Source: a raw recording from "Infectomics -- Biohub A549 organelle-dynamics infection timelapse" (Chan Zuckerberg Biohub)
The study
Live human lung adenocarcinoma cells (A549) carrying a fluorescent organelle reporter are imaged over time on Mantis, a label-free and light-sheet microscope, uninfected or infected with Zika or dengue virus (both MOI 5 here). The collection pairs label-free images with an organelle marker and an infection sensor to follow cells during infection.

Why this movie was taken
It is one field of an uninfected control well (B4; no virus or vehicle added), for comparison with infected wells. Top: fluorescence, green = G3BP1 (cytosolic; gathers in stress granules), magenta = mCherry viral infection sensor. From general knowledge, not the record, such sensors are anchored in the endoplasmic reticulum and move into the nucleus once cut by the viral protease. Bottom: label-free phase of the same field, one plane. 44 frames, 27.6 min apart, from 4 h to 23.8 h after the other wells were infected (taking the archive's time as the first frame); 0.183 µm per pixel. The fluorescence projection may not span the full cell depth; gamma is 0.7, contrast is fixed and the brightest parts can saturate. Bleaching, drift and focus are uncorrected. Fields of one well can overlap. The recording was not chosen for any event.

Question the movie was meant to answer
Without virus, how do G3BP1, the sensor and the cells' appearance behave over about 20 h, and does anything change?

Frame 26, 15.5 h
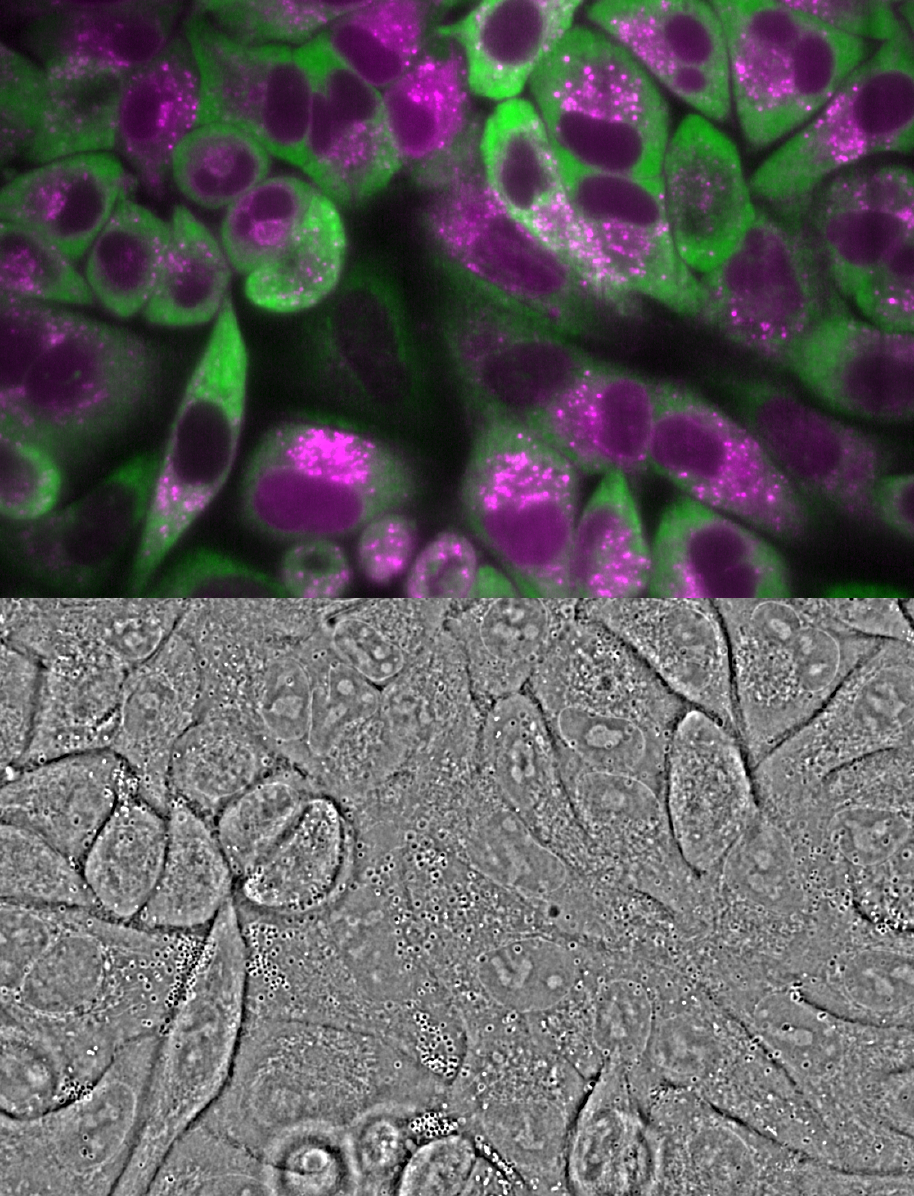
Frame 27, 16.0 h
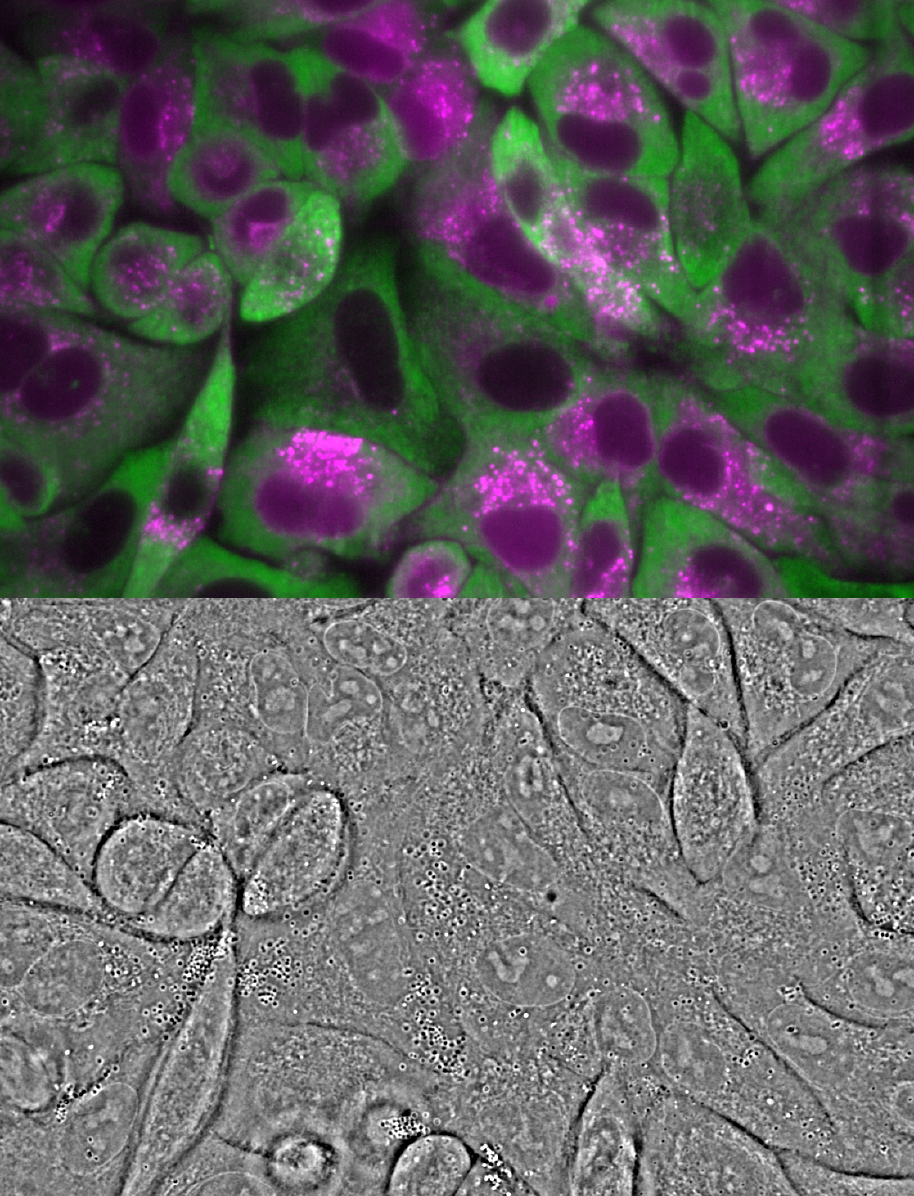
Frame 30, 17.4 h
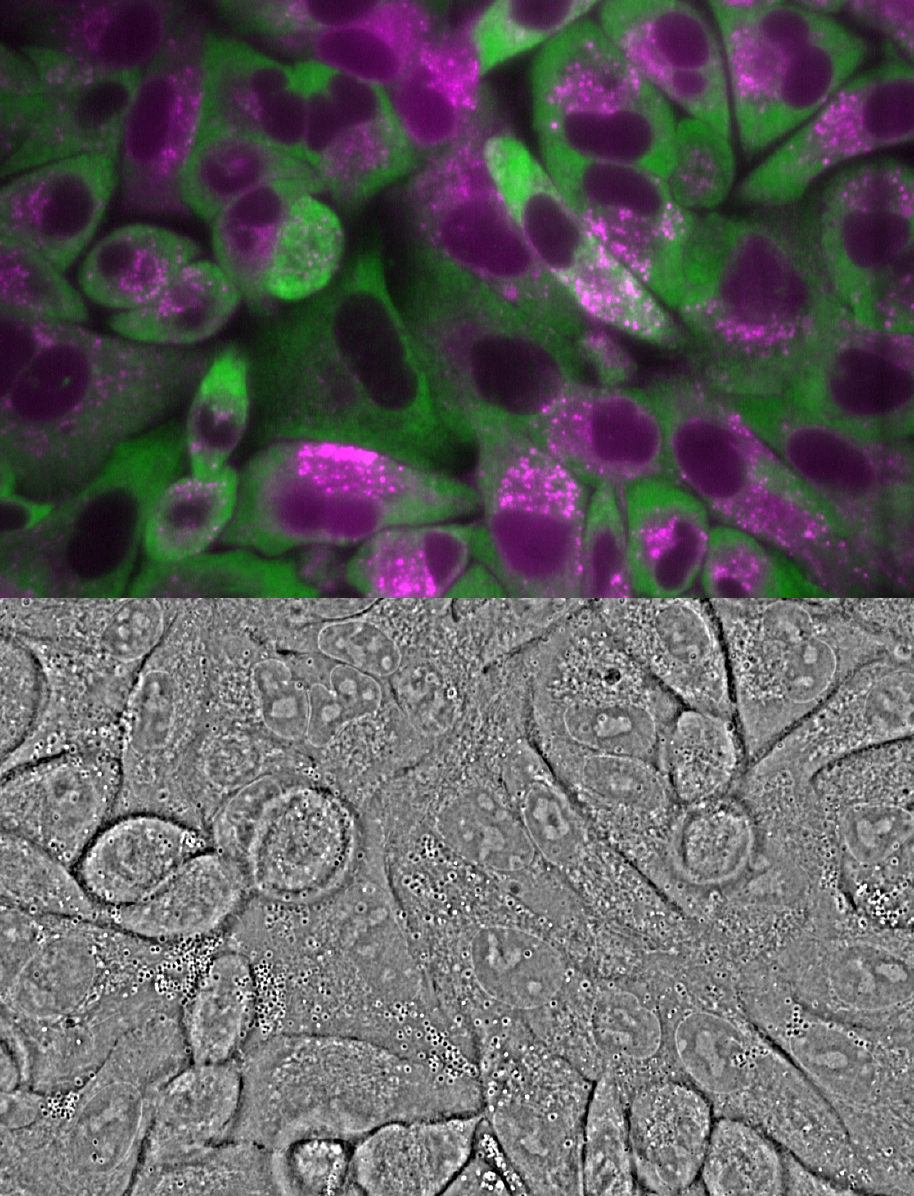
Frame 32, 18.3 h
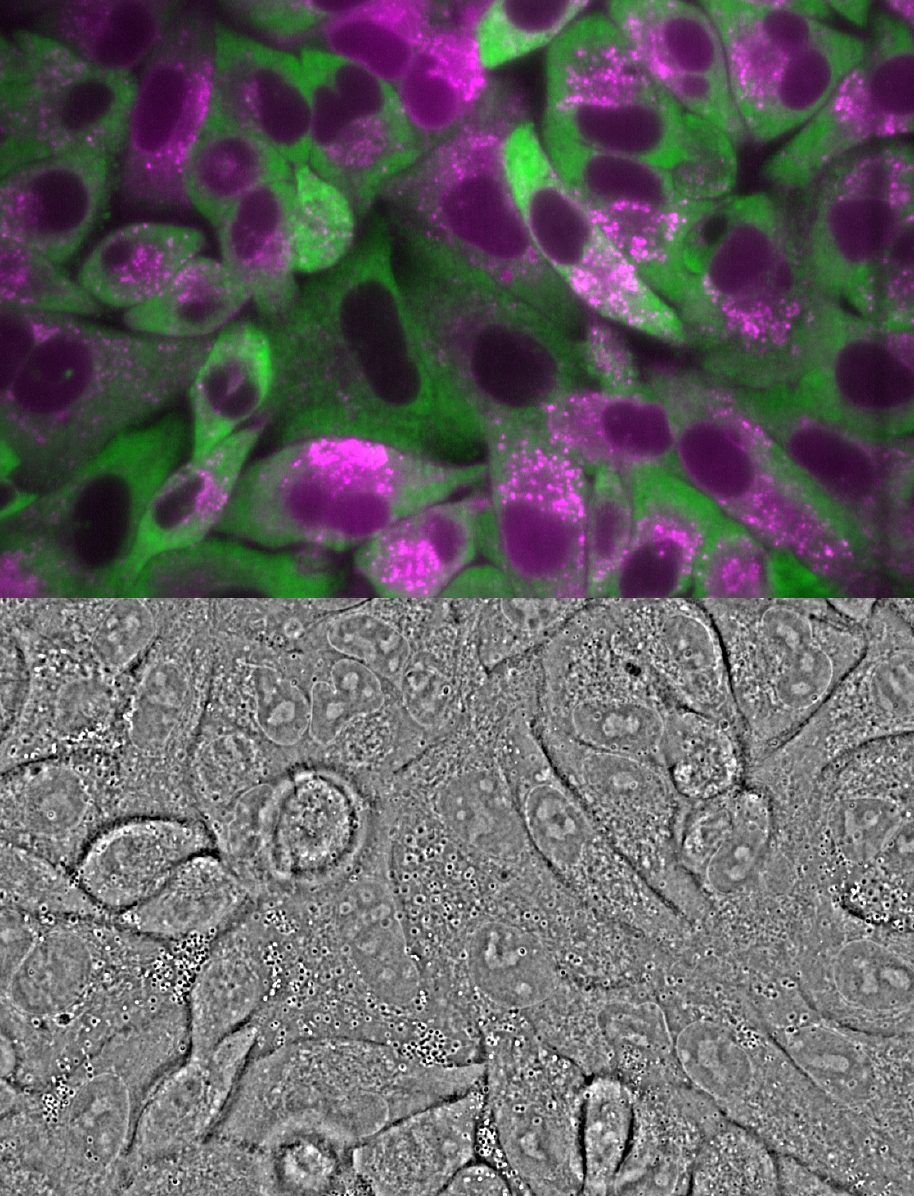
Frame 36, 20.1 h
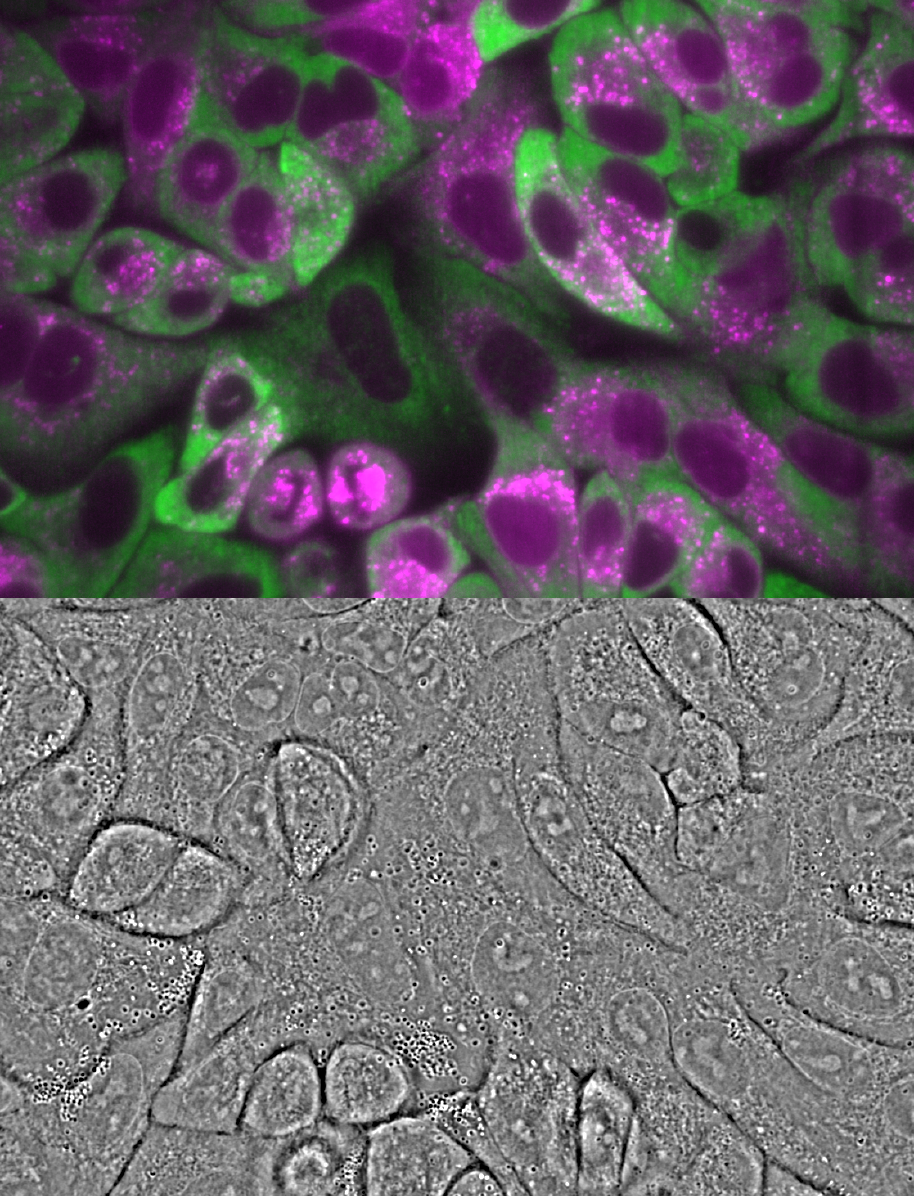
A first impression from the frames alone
Daughter nucleus looks like a ring around a persistent central sensor spot. Seen: after this division the upper daughter's G3BP1-free nucleus repeatedly shows an mCherry spot or cluster at its centre, and by 21.5-22.9 h it reads as a ring. The notes do not describe it. The mother's nucleus was notched beside its puncta for hours before mitosis, and the lower daughter's nucleus is also indented. Inference: chromosomes may have re-formed a nucleus around trapped sensor compartments, giving a doughnut-shaped or deeply invaginated nucleus. Puncta lying above or below a normal nucleus would look the same in a projection.

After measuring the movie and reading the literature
A newborn nucleus looks like a lasting ring
In one of 12 divisions looked at in an uninfected well, one daughter's nucleus first forms as a crescent cupping sensor-labelled compartments and then looks like a ring around them for about five hours; doughnut-shaped nuclei arising this way are already known, and this projection cannot show whether the hole is real.

What cannot be tested comes first. These are projections with no chromatin, lamin or organelle marker, so a hole through the nucleus, a deep pit and organelles resting on an intact nucleus cannot be told apart directly. The claim is about one nucleus.

The ring-like appearance is real. The mother's nucleus is notched beside its sensor-rich region from the start and she divides at 14.6-15.1 h. At 15.1-15.5 h the upper daughter's G3BP1-free area is a crescent cupping sensor-bright cytoplasm. It closes over about three hours, and from 18.3 h the sensor spot is surrounded by dark in all eight directions, earlier than first reported. Until 23.3 h one main cluster, 2.5-3.6 µm wide, stays near the centre while the nucleus moves, within 0.19 radii in 10 of 12 frames. Under one fixed rule this nucleus qualifies in 12 of 13 frames; the longest other over-nucleus track in three fields of the well is 6 detections. That persistence and the crescent birth are the main evidence for a nucleus re-formed around cytoplasm, as a doughnut or deep cup (about 0.65; a true through-hole about 0.35).

Several results go against it. G3BP1 at the spot rises by only 9-27% of the nucleus-to-cytoplasm step. My first comparison made this look special, but it was not scale-matched. Measured alike, a third of other sensor clusters over nuclei in this movie, and about half in a second field, have as large a green-to-red ratio. The rise excludes mCherry spill but not organelles lying on the nucleus (about 0.29). Phase shows no clear hole. At 23.8 h the spot is off-centre and the ring rule fails. The projection could therefore have produced the ring look; averaging or excerpting could not, because consecutive frames agree.

Dented newborn nuclei are common: six of 12 division sites clearly show brief horseshoes, dents or slits, but a lasting ring appears at only one site. In four other movies none was found, with an imperfect search. One horseshoe in another field of the well reopened.

No paper accompanies the record, which does not mention nuclear shape. The kind is known. Excess TPX2 gives doughnut telophases and then doughnut nuclei, with centrosome and Golgi in the hole (PMC7072206). Without Aurora A activity new nuclei bend round the poles (PMC12669695), and toroidal nuclei are reported in most screened lines (PMC10822581). What is left is one live example in an untreated A549 well. Its cause, and any inheritance of the mother's notch, are untested.

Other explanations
1. One-sided pit or tunnel seen end on: about 0.30 (part of the 0.65). For: partial G3BP1 rise; open crescent earlier.
2. Organelles above or below an unbroken nucleus: about 0.29. For: the matched control shows other over-nucleus clusters often carry a similar G3BP1 rise; one such track lasted 6 detections; the spot leaves the centre at frame 44. Against: continuity from the telophase concavity and 12 frames of central position.
3. Sensor or aggregate inside the nucleus: about 0.04. Against: coarse cluster traced from polar cytoplasm; uninfected well.
4. Bleed, drift or focus artefact: about 0.02. Clusters over dark nuclei with almost no green rise (6-detection track, median ratio 0.02) show that spill-over is far below 0.12-0.17. Bleed is excluded; the rise being specific to a hole is not shown.

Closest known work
- PMC7072206 (opened), nearest: TPX2-overexpressing RPE-1 cells form doughnut-shaped chromatin in telophase around persisting asters, kept into interphase, with centrosome and Golgi in the hole and lamin B1 lining it; filmed with a DNA dye. Same: timing, doughnut at telophase, material in the middle. Differs: forced TPX2, direct markers, cell line, many cells. Left as new here: one untreated-well A549 example with the crescent-to-ring sequence and about 5 h of persistence; no new mechanism.
- PMC12669695 (opened): without Aurora A activity, chromosome sets and new nuclei bend round NuMA-rich poles. Differs: drug or siRNA; the passages read describe bent nuclei, not sealed rings.
- PMC10822581 (opened): toroidal nucleus as a chromosomal-instability marker with cytosolic components in its void, in 80% of screened cell lines per its citation of Almacellas 2021. Differs: image-scoring tool.
- PMC8414588 (opened): review linking toroidal nuclei to lysosomal dysfunction. PMC8032240 (Almacellas 2021) could not be opened.
- PMC9107791 (listed in a check, not opened): yeast nuclei engulfing cytoplasm after genotoxins.

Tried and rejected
- Threshold segmentation merged the sister nuclei; replaced by circle fits.
- Ring detector in five movies: found this nucleus, but most of its 28 longer tracks were mottled or puncta-covered cells; not used as a frequency.
- G3BP1/mCherry ratio as proof of a cytoplasmic plug: first comparison was at a mismatched scale. The matched control removes it as specific evidence; it still excludes bleed-through.
- Phase as proof of a hole: uninformative.
- Census of 12 division sites: brief horseshoes, dents or slits clear at A, E, F lower, H, I, K; C obscured; some daughters leave view or focus. Lasting closed ring at 1 of 12 sites (F upper).
- A nucleus near x 738, y 520 has a central G3BP1 spot that widens from frame 1 to about 19, with no division seen.

